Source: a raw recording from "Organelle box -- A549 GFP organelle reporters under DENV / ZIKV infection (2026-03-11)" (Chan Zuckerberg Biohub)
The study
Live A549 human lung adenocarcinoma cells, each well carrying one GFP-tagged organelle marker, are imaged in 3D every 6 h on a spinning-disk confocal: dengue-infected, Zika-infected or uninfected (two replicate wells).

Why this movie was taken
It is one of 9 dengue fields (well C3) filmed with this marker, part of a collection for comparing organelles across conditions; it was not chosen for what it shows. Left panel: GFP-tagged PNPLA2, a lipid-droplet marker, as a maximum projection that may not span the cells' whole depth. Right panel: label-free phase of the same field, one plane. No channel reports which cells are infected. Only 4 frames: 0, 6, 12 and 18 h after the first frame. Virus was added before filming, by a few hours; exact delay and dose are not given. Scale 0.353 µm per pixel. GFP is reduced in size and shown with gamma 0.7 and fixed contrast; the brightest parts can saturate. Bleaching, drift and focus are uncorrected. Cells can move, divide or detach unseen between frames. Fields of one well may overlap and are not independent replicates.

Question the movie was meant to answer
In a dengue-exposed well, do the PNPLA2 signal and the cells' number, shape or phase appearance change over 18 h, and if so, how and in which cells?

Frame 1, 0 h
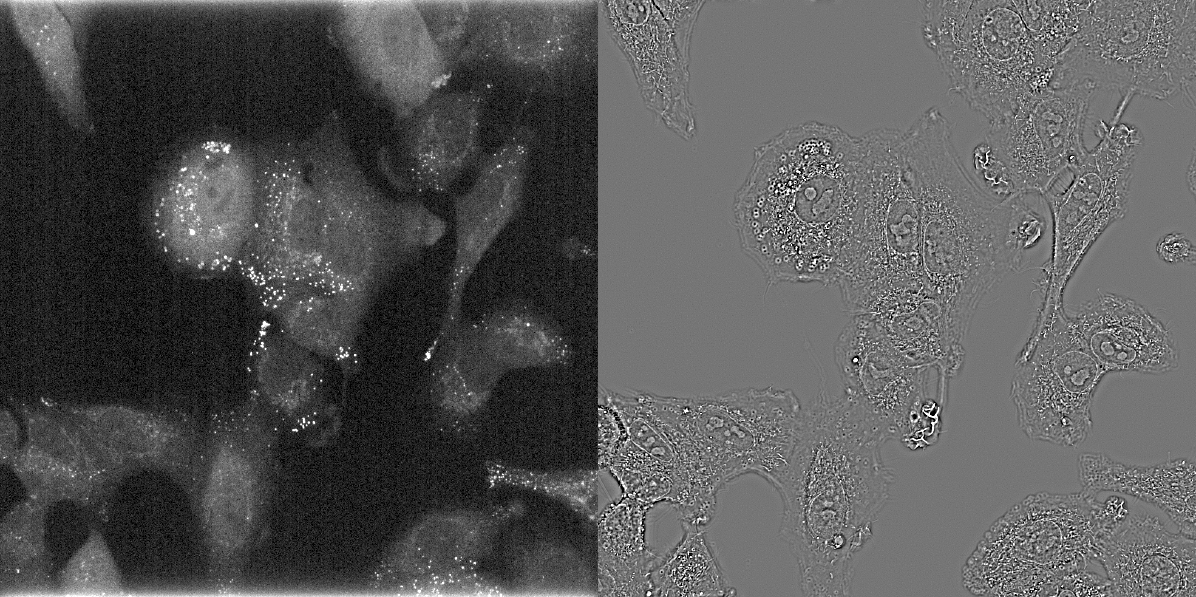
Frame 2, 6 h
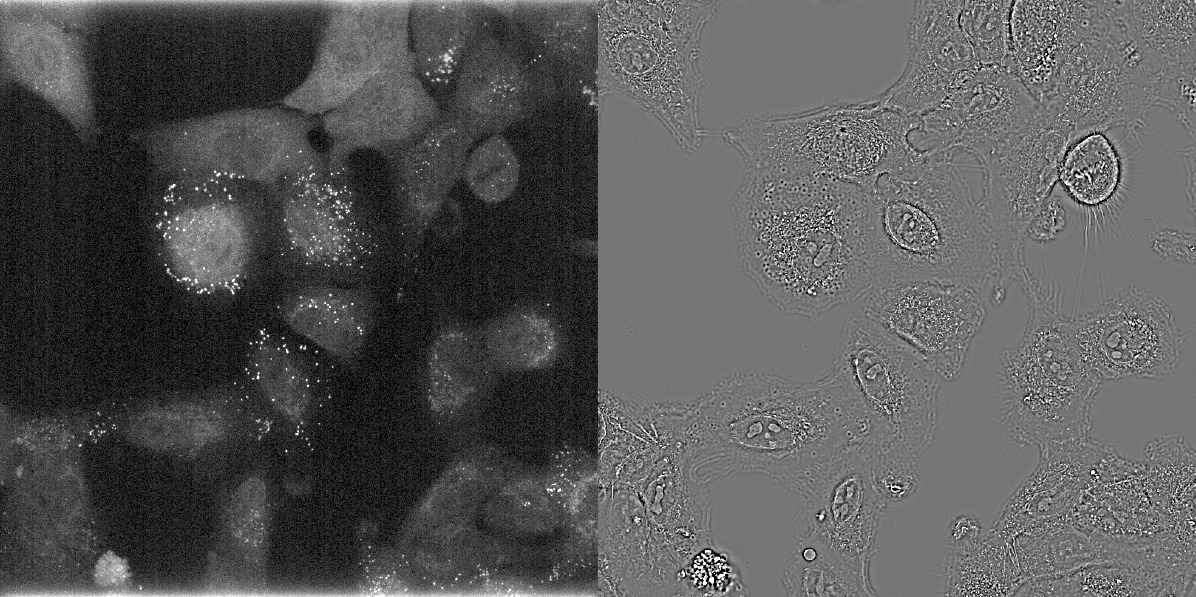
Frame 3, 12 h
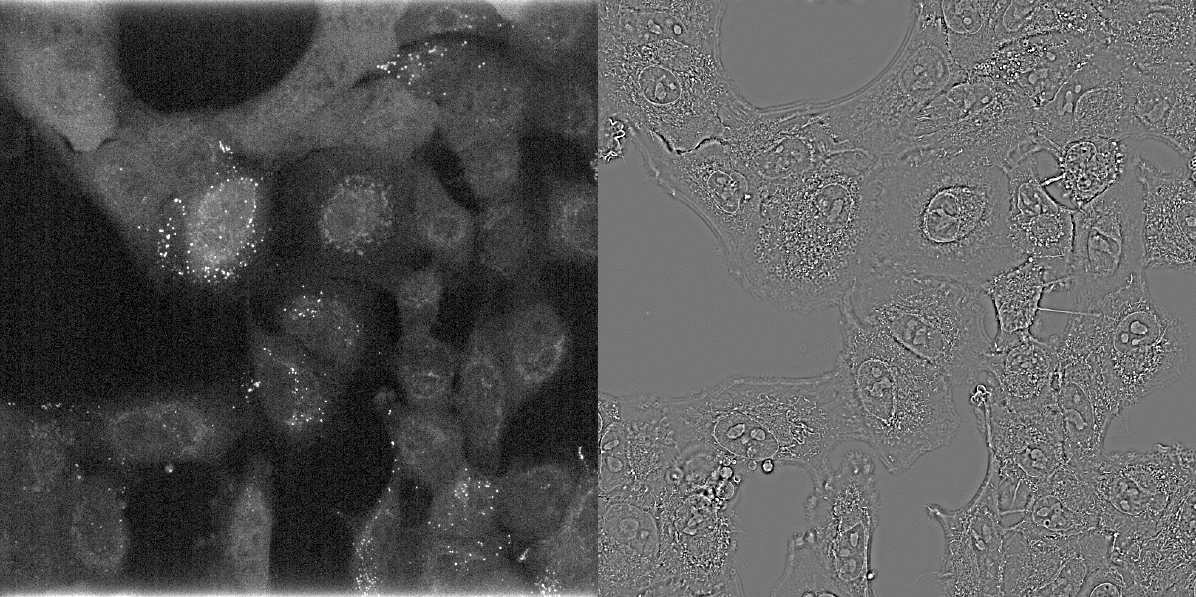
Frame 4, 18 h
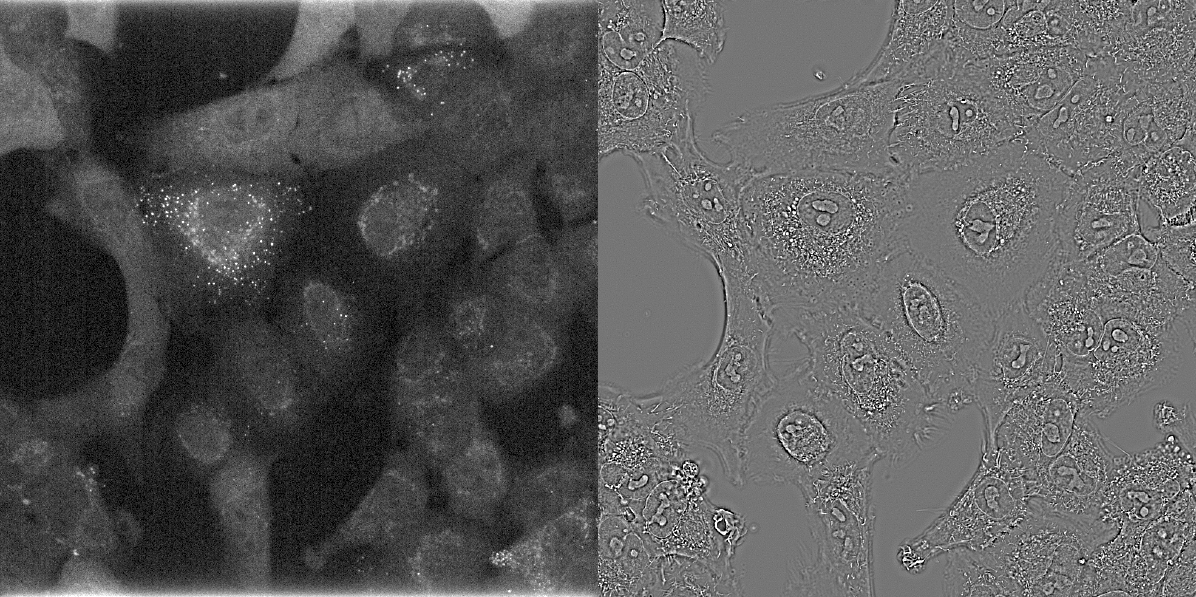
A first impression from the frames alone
Droplet-bound PNPLA2 puncta per cell area fall by about half, mostly between 6 and 12 h, while the diffuse pool stays level. Measured (notes): puncta per area of cell fell by about half here and by about 60% in two other fields of this dengue well. In three uninfected fields they fell by 0 to 30%, and total puncta there rose. The level diffuse signal and the neighbouring cell that gains puncta argue against bleaching or focus alone. Known: dengue can deplete droplets by lipophagy (PMC3185800), but another study found more droplets in infected cells (PMC2760139). Inference: in this window infection, or an indirect well effect such as density or nutrient use, reduces droplet-loaded lipase. The cause is uncertain because this is one well and no cell is marked as infected.

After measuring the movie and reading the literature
Lipase dots on fat droplets fade in virus wells
In 3 of 3 dengue-exposed fields from one well, bright dots of a fat-droplet enzyme became sparser or dimmer over 18 hours than in 3 of 3 uninfected fields, but uninfected cells also lost bright dots, one Zika field behaved similarly, and no cell is known to be infected, so the cause is untested.

What cannot be tested comes first: no cell is known to be infected, each virus has one well, plate row tracks treatment, and no dye reports neutral lipid. Cause is therefore untested.

PNPLA2 (ATGL) starts triglyceride breakdown and appears as bright dots on droplets over a diffuse pool. In the main dengue field, dots per 1000 µm² of cell go 37, 31, 20, 18 while the diffuse level goes 0.112 to 0.103. Covered area grows from 44 to 66%, so about half of that fall is dilution; the absolute count falls by 27%. In 3 of 3 dengue fields the density of clear dots drops between 6 and 12 h (ratios 0.61, 0.54, 0.42); in 3 of 3 uninfected fields it barely changes (0.98, 0.91, 1.00). The loss is widespread: cell-covered tiles without a clear dot reach 39-52% in dengue fields and 7-17% in uninfected ones.

Could imaging produce this? Blurring the 6 h dengue frames until enough dots vanish broadens the rest well beyond what is seen at 12 h, so uniform defocus is not the cause of that step. A projection that misses droplets entirely is not fully excluded. A 20-40% dimming of dots would give the same counts, so dots may be dimmer, not fewer; the unchanged diffuse signal argues against simple bleaching. Main at 18 h is broader and its last decline may be blur.

Several results go against a strong reading. Controls also lose bright dots: 39-60% per area at a strict threshold. For the brightest dots the main field equals one uninfected field (0.38 against 0.40), and that field also fell early (0.61 at 0-6 h). The one Zika field ends as low as dengue, so nothing is dengue-specific, yet its dots broaden throughout, so part of its fall may be focus. Crowding alone does not explain the excess: the densest field is uninfected and loses less at the two lower thresholds.

Neighbours differ. One droplet-rich cell goes from 72 to 114 dots with no more total dot light, while an adjacent cell, apparently the same one over time, goes from 73 at 6 h to 21 at 12 h.

Faster droplet turnover on virus exposure is the leading inference (~40%), barely ahead of a well or handling effect (~35%). The nearest paper opened reports droplet gain then loss within 24 h of Zika infection in Huh7; a review reports dengue depletion, and another study the opposite. What is left as new is the A549 PNPLA2 readout and its timing in one well. The record reports no result, and no paper on it was found.

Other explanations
(a) Well, plate-row or inoculum/medium effect without replication, ~35%. For: 3 of 3 C3 fields step together; single wells; row confounding. Against: nothing decisive; both control wells lack the step, but they are in other rows.
(b) Density or nutrient use as sole cause of the excess, ~10%. For: all fields become denser and lose bright puncta. Against: the densest field is uninfected and loses less at 0.045 and 0.07.
(c) Focus or a projection that misses droplets, ~10%. For: phase focus shifts at 6 h; main 18 h and ZIKV puncta are broader. Against: 6-12 h DENV puncta do not broaden and the 6 h phase shift also occurs in controls. Droplets leaving the projected depth altogether would not broaden the rest, so this is not fully excluded.
(d) Bleaching as cause of the excess, ~5%. For: a 20-40% dimming of puncta would suffice. Against: diffuse signal in the same DENV images is unchanged at 6-12 h (0.111 to 0.112, 0.105 to 0.104, 0.098 to 0.101). Replenishment of the diffuse pool could mask it.
(e) Droplet-poor cells entering or being born: contributor. For: area grows; one cell holds 28% of main's 18 h puncta. Against: totals fall in 3 of 3 DENV fields; one apparently followed cell loses puncta.
(f) Lipase leaving droplets that persist: not testable.

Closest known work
Nearest: PMC12645520 (opened, passages read). ZIKV-infected Huh7 imaged live: droplet number rises, then falls within 24 h, with perinuclear migration; said to match the authors' earlier DENV data. Same: loss within a day. Differs: Huh7, mock controls and replicates, dsRNA marking, BODIPY in fixed cells. New here: only the A549 PNPLA2-GFP readout and a dengue-well step between 6 and 12 h of filming, in one well.
PMC3185800 (opened, passages): review; DENV lowers droplet volume and triglyceride through autophagy. Same direction, no PNPLA2.
PMC9667116 (opened, passages): ZIKV in Huh7 shrinks droplets and lowers triglyceride; ATGL protein unchanged at 24 h, consistent with a level diffuse pool.
PMC2760139 (opened, passages): DENV raises droplet amount about 3-fold per cell; opposite direction.
PMC9604479 (opened, passages): uninfected A549 hold many droplets, which support growth and starvation survival; makes a non-viral shared decline plausible, but does not show one.
PMC7316345 and PMC10171163: search results only, not opened.

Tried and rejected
Phase granule density as an independent droplet readout: rejected, it dips with the 6 h focal shift in infected and uninfected fields. First 6 h circle missed the droplet-rich cell; redone in a check. Uniform blur for 6-12 h DENV loss: rejected after calibration; not rejected for part of main 18 h and ZIKV. A few rich cells driving the loss: rejected by tile analysis. Single permissive threshold: replaced by a sweep. 'Earlier in Zika' as a finding: dropped, one field with broadening puncta. The other DENV fields and ZIKV_1 were not opened (limit of 5).

